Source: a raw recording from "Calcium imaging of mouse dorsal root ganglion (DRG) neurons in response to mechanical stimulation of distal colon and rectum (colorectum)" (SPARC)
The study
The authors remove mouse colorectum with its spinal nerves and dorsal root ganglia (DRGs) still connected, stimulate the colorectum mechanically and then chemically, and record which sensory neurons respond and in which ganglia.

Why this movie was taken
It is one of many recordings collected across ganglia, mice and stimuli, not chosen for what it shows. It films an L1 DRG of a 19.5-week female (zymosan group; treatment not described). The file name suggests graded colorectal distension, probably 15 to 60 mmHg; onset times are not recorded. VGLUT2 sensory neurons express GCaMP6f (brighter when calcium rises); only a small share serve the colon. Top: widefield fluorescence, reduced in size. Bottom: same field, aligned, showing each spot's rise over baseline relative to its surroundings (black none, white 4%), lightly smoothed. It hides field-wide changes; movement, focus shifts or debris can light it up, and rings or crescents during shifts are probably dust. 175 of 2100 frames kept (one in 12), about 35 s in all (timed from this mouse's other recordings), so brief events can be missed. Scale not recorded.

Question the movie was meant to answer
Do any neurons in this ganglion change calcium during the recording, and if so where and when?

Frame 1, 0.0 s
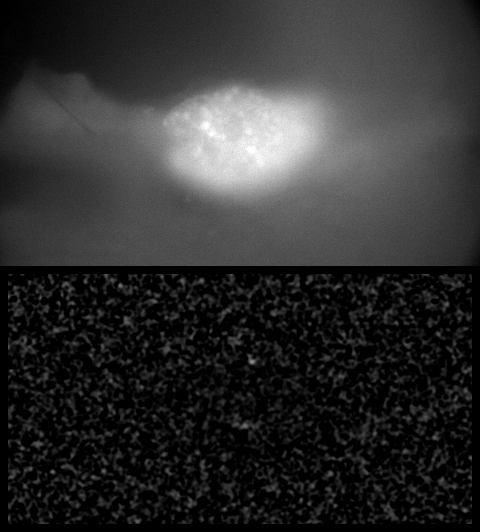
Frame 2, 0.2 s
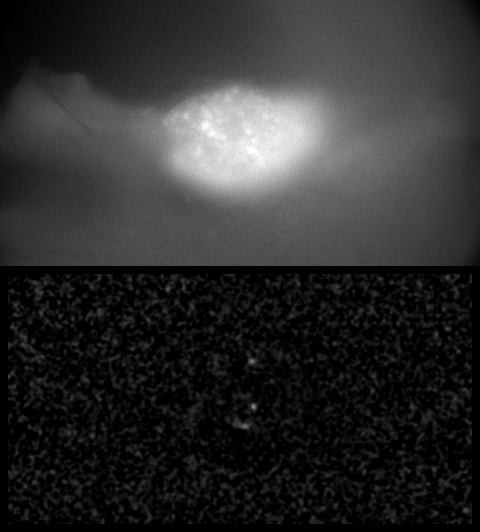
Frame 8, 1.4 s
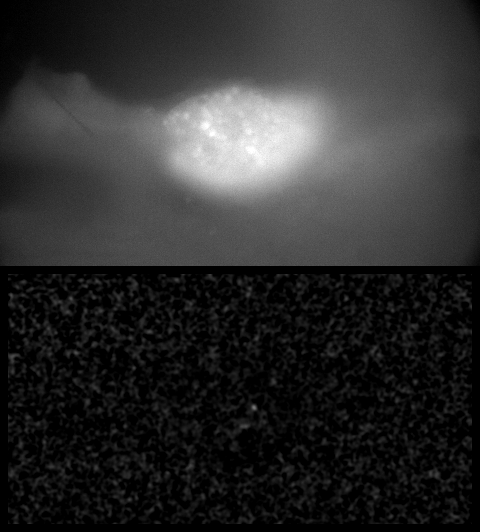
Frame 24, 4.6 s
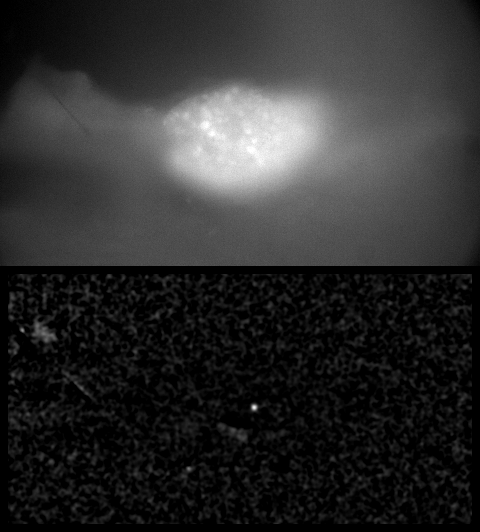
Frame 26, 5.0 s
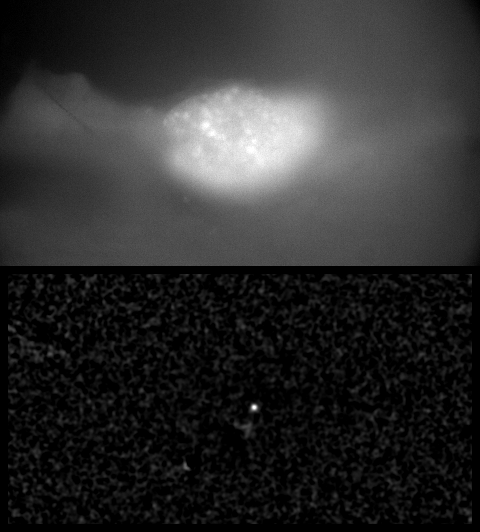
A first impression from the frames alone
One neuron fires from the first frame and slows progressively, with one late isolated discharge. Seen: about a dozen separate calcium transients, roughly 0.6 to 1.4 s apart up to 8.3 s, then about 2 s apart, then a 9 s gap before an isolated one at 21.9 s, and none visible afterwards. Each rises fast and falls in 0.5 to 1 s while the ganglion is nearly still. Established: somatic GCaMP transients in DRG neurons follow spikes that invade the soma. Inference: this is ongoing or decaying activity, not a step-locked stretch response. It could be spontaneous ectopic firing (inflammation, dissection injury) or the tail of a discharge evoked before recording began. The gradual lengthening of intervals fits adaptation better than an abrupt loss of input.

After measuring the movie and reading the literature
One ganglion neuron fires, apparently without the stimulus
One sensory neuron in a mouse ganglion pulsed five times before the first gut stretch probably began, and its pulses were not detectably tied to the stretch steps in either of two runs, which suggests ordinary ongoing firing, although its cause was not tested.

First, what counts against a strong reading. Step times are not recorded for this movie, the test for stimulus locking has limited power, and the cause of the firing could not be tested. This is one cell in one mouse.

The cell itself is real. A compact spot about 6 pixels wide rises 2-5% above its surroundings in discrete transients that fade within about a second. It peaks at 5.8%, where 95% of control positions stay below about 2%. Soma and focus both decline over the movie (raw correlation 0.63), but with slow trends removed focus and displacement explain nothing (0.00, -0.05, 0.03). The transients are in the unsmoothed panel, so display processing did not create them. One-in-12 sampling can merge fast spikes, so events are not spike counts.

The slowing is not established. All intervals together lengthen (rho 0.85), but the early train does not do so significantly (7 intervals, rho 0.58, p=0.18), and nothing similar appears in the two other recordings with enough events. Calcium drive rises to about 6 s and falls after 8 s. An event at 18.9 s fills the supposed long gap. My earlier idea that transients grow as they spread out also failed: it depends on the threshold.

Was it stretch? In the S1 movie of the same dataset, tissue displacement shows four steps beginning at 4.4, 10.9, 17.3 and 23.7 s. If L1 shares this timing, 5 of 12 events precede the first step, 6 fall inside steps and 1 outside. No locking was detected in either of two distension runs (p=0.90 and 0.63), and the two runs do not match each other at the lag that aligns their movement (p=0.23). However, drive is slightly higher inside steps in both, and the same test flagged only 2 of 6 sources in the S1 control.

The neuron fires repeatedly in two of three further recordings of this ganglion, in different patterns, and only once in the third. The best account is irregular ongoing discharge, about 60%. Spontaneous colon contraction cannot be separated from it, nor can some stimulus modulation. Whether inflammation, dissection or normal excitability is responsible is unknown.

The source text I read reports evoked responses only. Ongoing firing is already known: by calcium imaging in DRG neurons of inflamed mice and in mouse and human gut nerves. What remains is a practical caution: such a cell could be miscounted as stretch- or shear-responsive from a single run.

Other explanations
1. Firing driven by spontaneous colon contractions (about 15%). For: the bath in the 2021 passages read lists no nifedipine, unlike 2019; muscular afferents sense contraction. Against: soma and displacement are uncorrelated, but gut tone was not recorded, so this is not separable.
2. Stimulus-modulated firing on top of ongoing activity (about 10%). For: events inside steps in both runs; slightly higher drive inside; weak test. Against: nonsignificant, and 5 of 12 events come before the first inferred step.
3. Rising pressure silences the cell (about 5%). For: drive per s over the four inferred steps 5.5, 1.2, 1.3, 0.3 (main) and 3.6, 3.8, 1.4, 0.7 (Lyr2_2d). Against: no recovery after the last step (-0.1, 0.9); only 2 runs; the slow decline may be partly focus; near-silence also in shear Lyr1.
4. After-effect of an unseen earlier stimulus, with adaptation, as the first reader offered (about 6%). For: a second spot at y=95, x=252 fades over the first 1-2 s in two movies; history unknown; all-interval trend positive. Against: frame 1 at quiet level; drive rises to about 6 s.
5. Excitation light onset (about 3%). For: early events in 3 of 4 L1 movies. Against: none early in shear Lyr2, and bursts up to 30 s later.
6. Motion, focus or dust (about 1% for the transients; more for the slow decline). See observation.

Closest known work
Nearest in phenomenon: PMC11017743 (opened, passages): spontaneous calcium transients in DRG neurons of inflamed mice, proved by lidocaine nerve block. Same: ongoing somatic transients. Differs: in vivo L4, GCaMP6s, paw or joint, minutes of baseline and a block.
Nearest in preparation: PMC7991386 (opened): same lab and indicator; single-spike transients at 0.5-2 Hz, about 1.3 s long; evoked only.
PMC6513768 (opened, passages): transients matched to intracellular spikes, above 3% each; lumbosacral, evoked.
PMC4983623 (opened, passages): mouse colonic afferents discharge at about 3 impulses/s without pressure change; multi-unit nerve recording.
PMC5754853 (opened, passages): 17 of 21 human muscular gut afferents fire spontaneously.
PMC6288476 (opened, passages): review; muscular afferents respond to contraction, mucosal ones generally silent at rest.
PMC3791392: title and opening only.
Left as new: only an example in this ex vivo L1 preparation, in one cell; no new principle.

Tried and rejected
Withdrawn from my first draft: 'transients grow as they spread out'. At 1.5% the size trend before 9 s is 0.19, p=0.65; it is significant only at thresholds of 2.0-2.5% (p about 0.04, 6 and 5 events). Also softened: active in '3 of 3' other recordings is now 2 of 3 clearly.
Motion and focus as cause of the transients: rejected after removing slow trends. Display smoothing: rejected, as transients are in the unsmoothed panel. Sampling: one frame in 12 (about 5 per s) resolves second-long transients but can merge or miss spikes faster than about 2 Hz, so event counts are not spike counts and intervals are lower-resolution than they look. Spatial down-scaling and out-of-focus light dilute amplitudes, but cannot make a local timed pulse.
Saturation: 2.2% of central soma pixels are at 254 or above in main (30 of 175 frames have one at 255), 12.5% in shear Lyr2, so peaks there are clipped and its plateaus are not graded.
Lyr1/Lyr2 as simultaneous planes: not supported; motion is offset about 0.9 s with soma r=0.29. The best soma lag over the whole range was 0.59 at 9 s (main v Lyr2_2d), a maximum over many lags. The jump detector is weak for the small early L1 steps.

